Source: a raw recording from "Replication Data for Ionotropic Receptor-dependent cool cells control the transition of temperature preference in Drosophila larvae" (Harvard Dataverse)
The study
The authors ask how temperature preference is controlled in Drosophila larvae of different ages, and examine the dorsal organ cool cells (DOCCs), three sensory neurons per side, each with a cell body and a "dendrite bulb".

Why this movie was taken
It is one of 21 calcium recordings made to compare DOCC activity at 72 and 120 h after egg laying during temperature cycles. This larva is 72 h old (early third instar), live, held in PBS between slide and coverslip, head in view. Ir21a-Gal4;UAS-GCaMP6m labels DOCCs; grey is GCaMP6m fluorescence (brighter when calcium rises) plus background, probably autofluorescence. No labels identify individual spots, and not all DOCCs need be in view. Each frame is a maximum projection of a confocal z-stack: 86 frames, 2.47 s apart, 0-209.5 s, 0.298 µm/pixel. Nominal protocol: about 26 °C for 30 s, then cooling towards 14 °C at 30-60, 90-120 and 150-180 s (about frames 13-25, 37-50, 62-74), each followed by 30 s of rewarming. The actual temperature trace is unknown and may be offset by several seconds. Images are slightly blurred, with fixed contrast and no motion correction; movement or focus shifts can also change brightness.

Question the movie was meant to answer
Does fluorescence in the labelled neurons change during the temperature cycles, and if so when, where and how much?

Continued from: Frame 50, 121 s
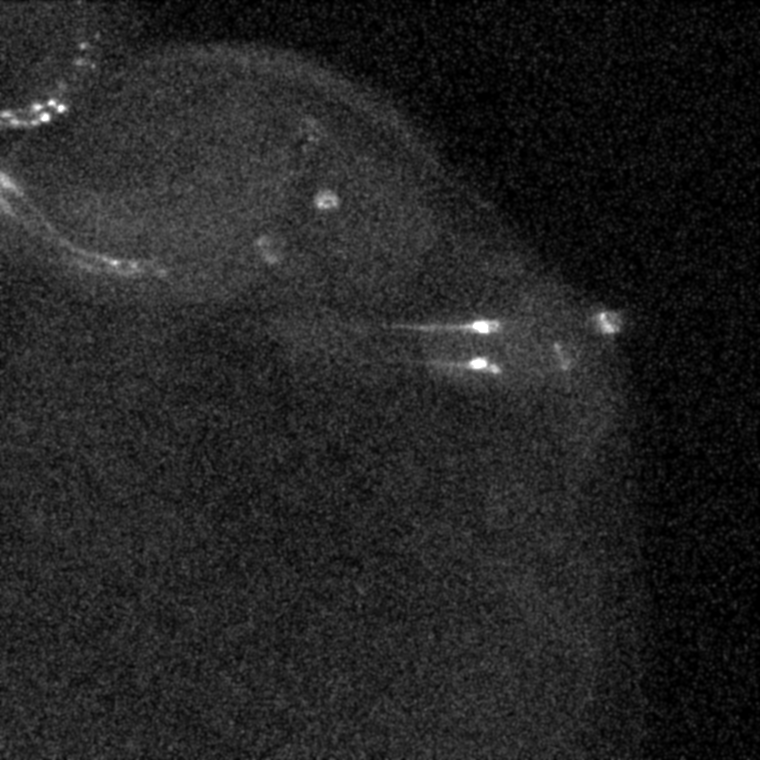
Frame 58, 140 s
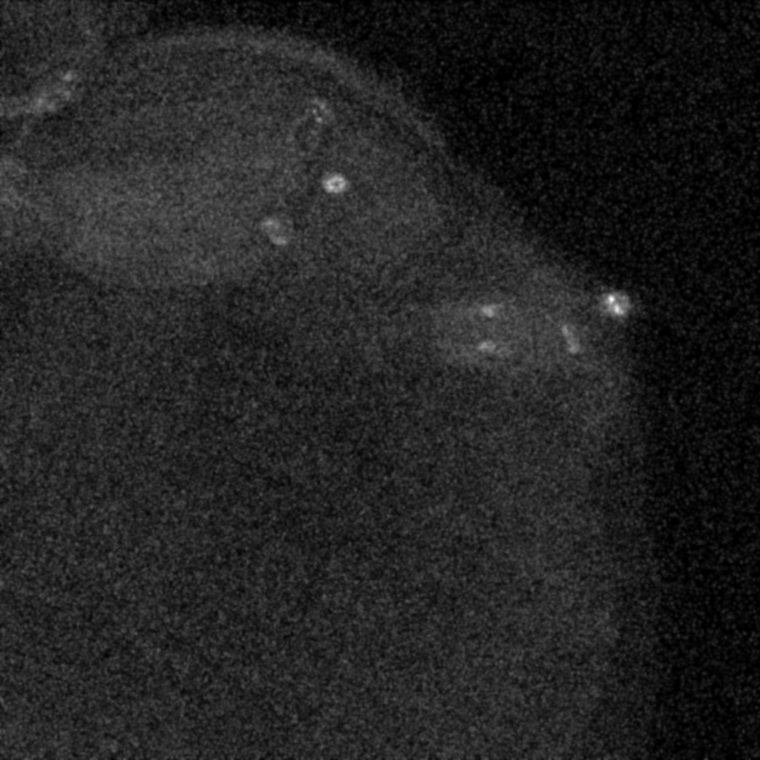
Calcium falls in the cool cells on the second rewarming. The bulbs' clipped area shrinks from about 126 s, and both dim together, steeply between 131 and 138 s, as expected when warming shuts the Ir21a-dependent current. The dendrites disappear from their rear ends forward, which fits overall dimming because the thinnest parts go first, though tilt out of the imaged depth could add to it.

The rear beaded line and granular row fade too, and slightly earlier. They are near their warm level by about 136 s, when the bulbs are still several times above theirs and continue downward. A shared depth shift therefore cannot explain the whole fall.

The ring-like spots and tip cluster show no fall: the brightest keeps its ring and its two neighbours become clearer. Structures that ignore both cooling and warming are probably cuticular sense organs, brought slightly better into focus here.

Most of the movement comes late, when the head shifts almost as one piece, the bulbs nearly as far as the tip and rings.

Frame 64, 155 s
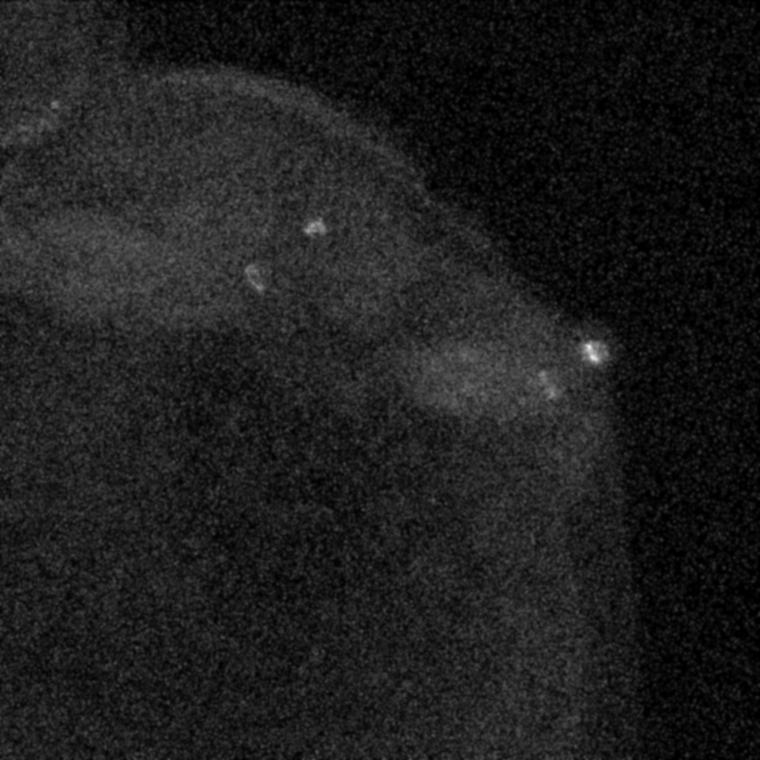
The cool cells return to baseline, and the larva repeats the movement seen early in the second cooling: a small tip retraction, then a fast whole-head swing. The dendrite bulbs fade through late rewarming into the background glow by 150-153 s, while the oval tissue around them keeps its glow and the rear markers change little. This local loss fits calcium clearing after warming. About five seconds into nominal cooling there is no new rise, much as at this point in the second cycle.

After staying nearly still, the tip draws about 2 µm toward the rings at 153 s as the neighbouring rod broadens; by 155 s the head has swung about 14 µm and the ring-to-tip distance is restored. Muscle contraction is the likely cause. Recurrence within seconds of nominal cooling hints at a cold-triggered reaction, but the head also moved while warm, and thermal shifts of the mount could add to it.

The brightest ring-like spot dims to an arc before the swing, its neighbour narrows and the third disappears, while the tip cluster stays bright. Tilt of cuticular structures explains this.

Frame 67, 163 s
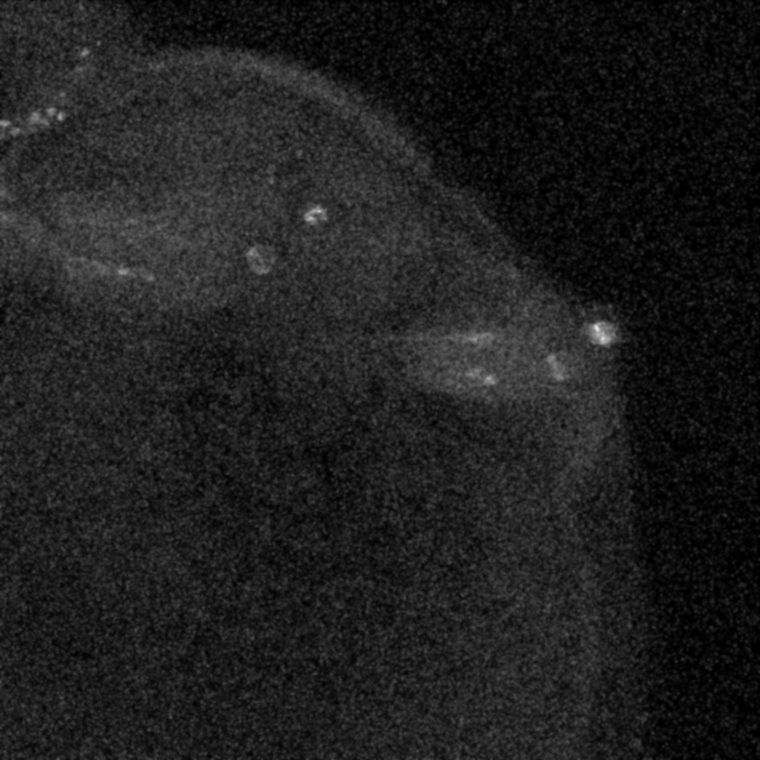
Calcium begins to rise in the cool-cell dendrite bulbs for a third time, about 10 to 13 s into nominal cooling. Both show faintly by 160 s and more sharply by 163 s, one with its dendrite, the other as a swelling with a bead in front. A response in all three cycles ties it firmly to temperature, and Ir21a-dependent entry into the endings is its likely source. The rear beaded line and granular row also sharpen by 163 s, so some shift in depth accompanies it and may help this first appearance.

The two clearer ring-like spots reopen into rings around dim centres, the fainter one rounding most, without a cooling gain; the brightest is dimmer than in the warm. This reverses the tilt seen at 155 s, and the tip cluster also stays level, as expected of cuticular sense organs.

The tip moves slightly first, then tip and rings shift sideways together, mostly after 160 s, consistent with muscle action or thermal drift.

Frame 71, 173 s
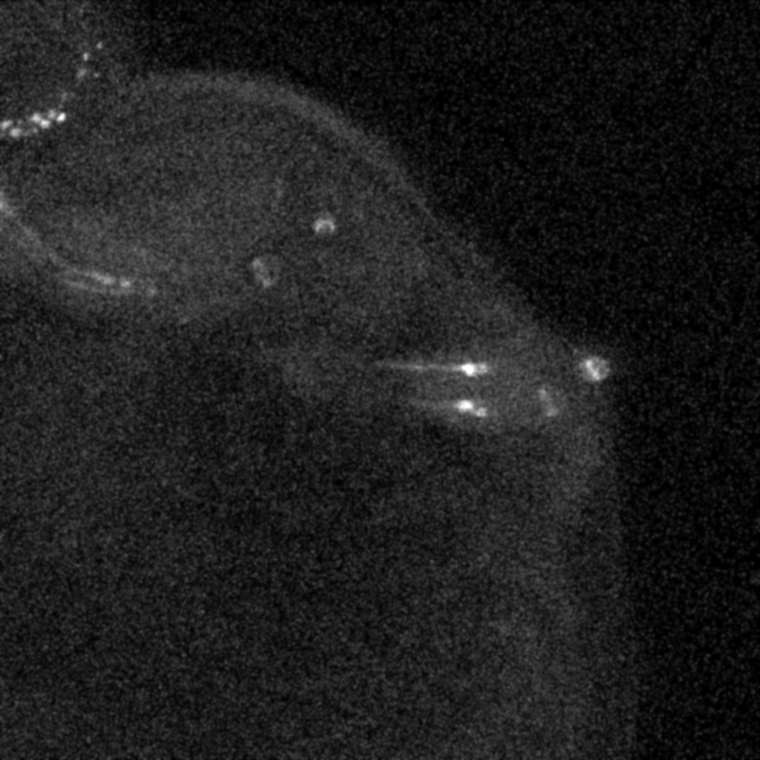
The cool cells give their third calcium rise, slower after the nominal switch than the first. Both dendrite bulbs brighten in steps from 165 s and are brightest at 173 s, where their centres begin to clip, while the dendrites behind them sharpen. Most of the gain precedes the head swing, so that movement did not start it. Calcium building through Ir21a-dependent current fits. The granular row and rear line also brighten by 165-170 s, so a shared depth shift probably contributes, although the bulbs' gain is proportionally larger.

The ring-like spots show no such response: the brightest reduces to an arc and its neighbour becomes a lopsided ring, probably through tilt. The tip cluster stays roughly level. Because these are probably cuticle, their silence says nothing against the neurons' response.

Between 170 and 173 s the tip swings about 12 µm, more than twice as far as the rings, while the granular row barely moves. A similar bend came equally late in the second cooling, probably muscle-driven and possibly cold-related.

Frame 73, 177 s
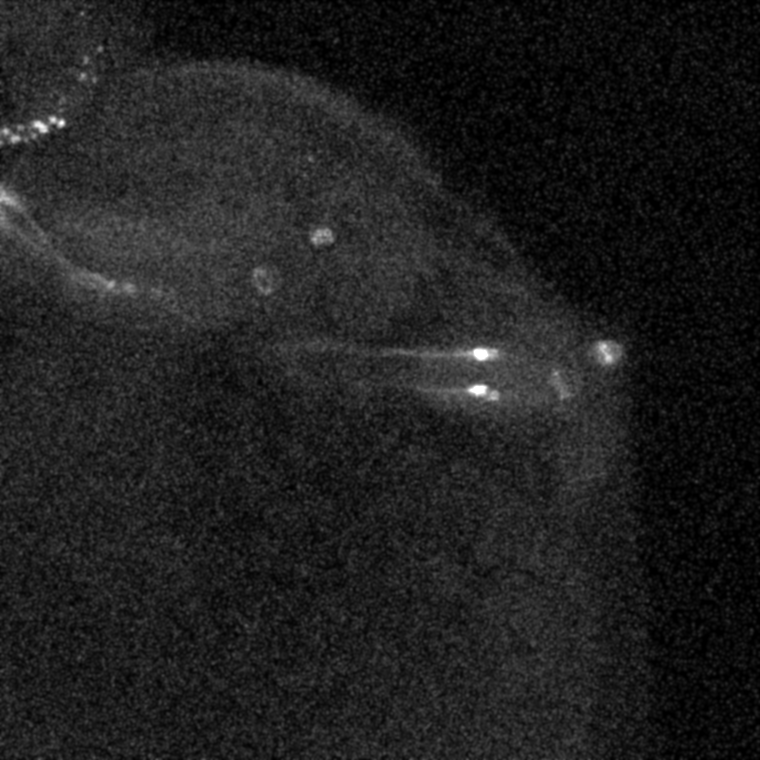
The cool cells keep gaining calcium late in the third nominal cooling. In both frames after 173 s the bulbs' clipped cores grow, and the better-seen dendrite can be followed farther back toward the place where the cell bodies should lie. The granular row is level by the second frame and the rear line does not gain, so a shared return to focus explains this last increase poorly. Continued Ir21a-dependent entry fits, although a slight tilt could also expose more of the dendrite.

The ring-like spots still show no cooling response: the brightest fills in from an arc to a patch and its neighbour reopens as a ring, most likely through tilt of cuticular structures.

The rings and granular row shift sideways first, by 175 s. The bulbs and tip then swing the other way together, their spacing nearly unchanged, so the head is pivoting and carries the dendritic endings with its tip, as expected for endings anchored in the dorsal organ.

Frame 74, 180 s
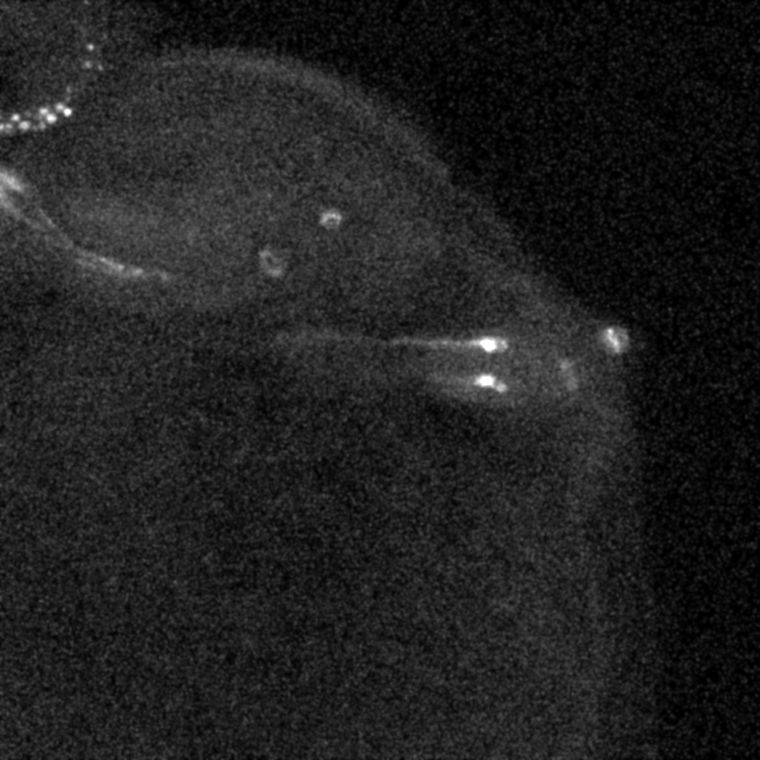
The cool cells hold their late-cooling calcium level as the third nominal cooling ends. Both dendrite bulbs stay bright, and the smaller bead in front of each remains distinct, the divided ending typical of these neurons. One dendrite is still easily followed, while the other dissolves into a diffuse streak. Because this change affects only one side, a slight roll or tilt explains it better than calcium falling in both. Clipping could hide small changes in the bulbs, and rewarming has had no time to act.

The ring-like spots, probably cuticular sense organs, only change outline: the brightest reopens from a patch to a ring and its neighbour becomes a broken ring, without clear overall gain. The tip cluster also stays roughly level.

The whole head moves forward and sideways, probably by muscle action or mount drift. The rings go farthest sideways and the bulbs least, less even than the tip ahead. Motion during each stack, sampled at different depths, could produce that mismatch.

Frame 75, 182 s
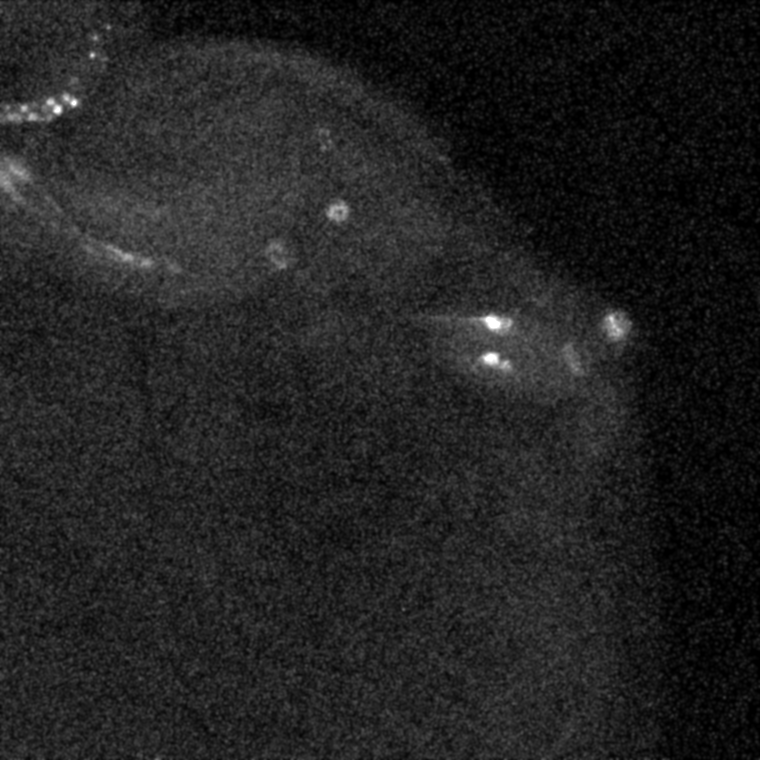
The cool cells' bulbs are still bright about two seconds into nominal rewarming, but the signal may be starting to fall. Their clipped cores shrink by about a quarter, and the thin dendrites lose much more, the longer one keeping only its front part and the other almost vanishing. Falling calcium would hide thin processes first. However, so abrupt a loss in one frame coincides with movement, and the granular row hardly changes, so tilt out of the stack probably explains most of it.

The ring-like spots show no drop: the brightest rounds into a full ring and brightens, its neighbour stays faint, and the third reappears as specks. A depth change in cuticular structures is the likely reason.

The head keeps moving sideways, but now the bulbs go farthest, more than twice as far as the rings and well beyond the tip, after lagging at 180 s. The two mismatches largely cancel, so a roll, or the stack sampling different depths at different moments, is likelier than loosely attached endings.

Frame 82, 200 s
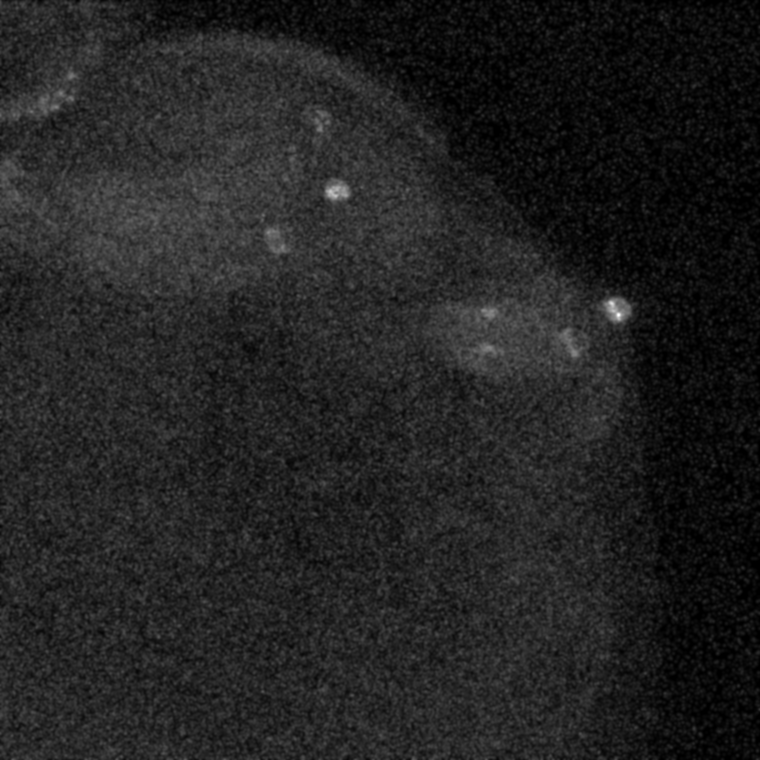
Calcium falls in the cool cells on the third rewarming. Both dendrite bulbs dim together from about 182-185 s, and by 200 s they are only faint specks, as warming should produce once the Ir21a-dependent current shuts. The dendrites are lost before the bulbs, as expected for thinner parts.

The rear beaded line and granular row fade too, but again ahead of the bulbs: by 192-195 s they are close to their warm level, while the bulbs still stand several times above theirs and keep dimming. A depth shift accompanies the response without accounting for all of it.

Meanwhile the tip cluster resolves into sharper points, the neighbouring rod becomes crisper, the third ring clears and the brightest ring-like spot flattens and fills in, perhaps slightly brighter, as in the first rewarming. Gains in these probably cuticular structures on warming fit focus rather than calcium.

The head swings sideways mainly by 185 s, the rings farther than the tip, then nearly settles, suggesting brief muscle action.

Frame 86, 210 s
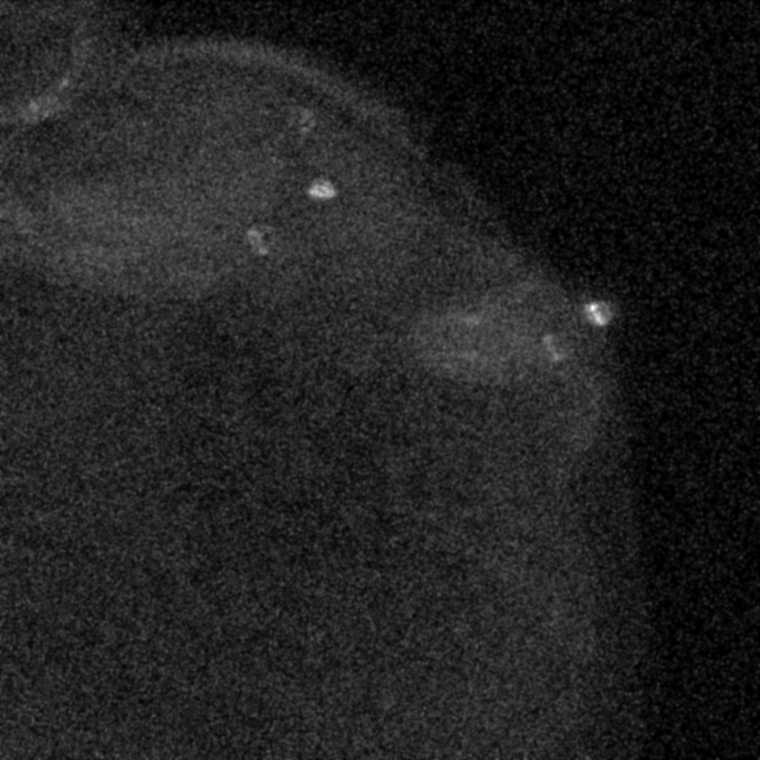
The cool cells complete their third return to baseline in late rewarming. The last trace of the dendrite bulbs thins from 202 s and is almost gone by 207 s, leaving one weak streak in the oval glow. The rear granular row and line, already at their warm level, stay unchanged, so this final loss is local and fits calcium clearing from the endings.

The ring-like spots show no matching fall. The brightest rounds, then flattens again without clearly dimming, while its neighbours stay faint; the tip cluster also holds.

The head shifts sideways by 202-205 s, then reverses and pulls back, the tip starting by 207 s and the rings following by 210 s. This tip-first withdrawal, probably muscular, occurs without nominal cooling, weakening my 155 s hint of a cold trigger.

Across three cycles, the paired bulbs, with their dendrites and the blurred patch behind them, rise on cooling and fall on warming. This 72 h larva's cool cells therefore very probably respond each time, although clipping and depth shifts prevent a reliable measure of how much.

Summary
The dorsal organ cool cells sense falling temperature through dendrites that end in bulbs near the larval head tip. In other work, Ir21a, Ir25a and Ir93a excite these cells during cooling, raising calcium that warming reverses (PMC4851551, PMC5052030). Here two dendrite bulbs, each a swelling with a smaller bead in front and a dendrite trailing rearward, brighten in every cooling and fade in every rewarming. A blurred patch 55-60 µm behind them, probably the out-of-focus cell bodies, brightens with them.

The bulbs rise from about 35 s, plateau by 47 s, fade from about 64 s and nearly vanish by 91-94 s. They rise again from about 99-101 s, plateau by 113-118 s, fade from about 126 s and are lost by 150-153 s. The third rise runs from about 160 to 177 s, and the third fade from about 182 to 207 s. The ring-like spots, the rod and the tip cluster show no cooling gain and are probably cuticular sense organs. The larva also moves throughout, with brief retractions at 96 and 153 s, each followed by a swing, and another pull-back at 207-210 s.

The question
Yes: fluorescence in the labelled neurons very probably changes in all three cycles. It changes in the dendrite bulbs, their dendrites and, weakly, the patch of probable cell bodies. The bulbs reach at least seven times their warm level above local background; clipping hides the true peak. Half of the visible rise is reached about 9, 16 and 18 s after the three nominal cooling switches. Sister 72 h and 120 h larvae show the same cycle in unmistakable cool cells, one with the same swelling-and-bead ending, so neurons are a better reading than mouthparts. Depth changes too: the rear granular row and beaded line brighten in the cold, and the brightest ring often dims. But those rear markers are near their warm level while the bulbs are still several times above theirs, so focus alone does not explain the response. Its calcium share cannot be separated here, the third cell of this side is not resolved, and one larva cannot settle how 72 h compares with 120 h.

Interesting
1. The granular row and beaded line could be unlabelled cuticle carried in depth as the mount cools, or something labelled. I moderately favour depth, because the brightest ring loses signal in the same periods. Larvae lacking GCaMP would show the markers' rhythm alone; a calcium-insensitive red reporter in the cool cells would give the bulbs' true calcium share, and Ir21a mutants should lose it.

2. The bulbs respond later in each cycle, and sister 72 h larvae show a similar lengthening. The temperature may lag more after the first cycle, or the cells may start from a less sensitive state. I lean toward temperature. Recording it beside the head, with randomised intervals between coolings, would decide.

3. Small retractions followed by swings soon after nominal cooling (96-99, 153-155 s), and late bends (111, 173 s), could be cold-evoked behaviour. I am unsure, because the head also moves while warm and the mount may drift. Recording many larvae with measured temperature, shuffled cycle timing, silenced cool cells and dead-larva controls would test this.

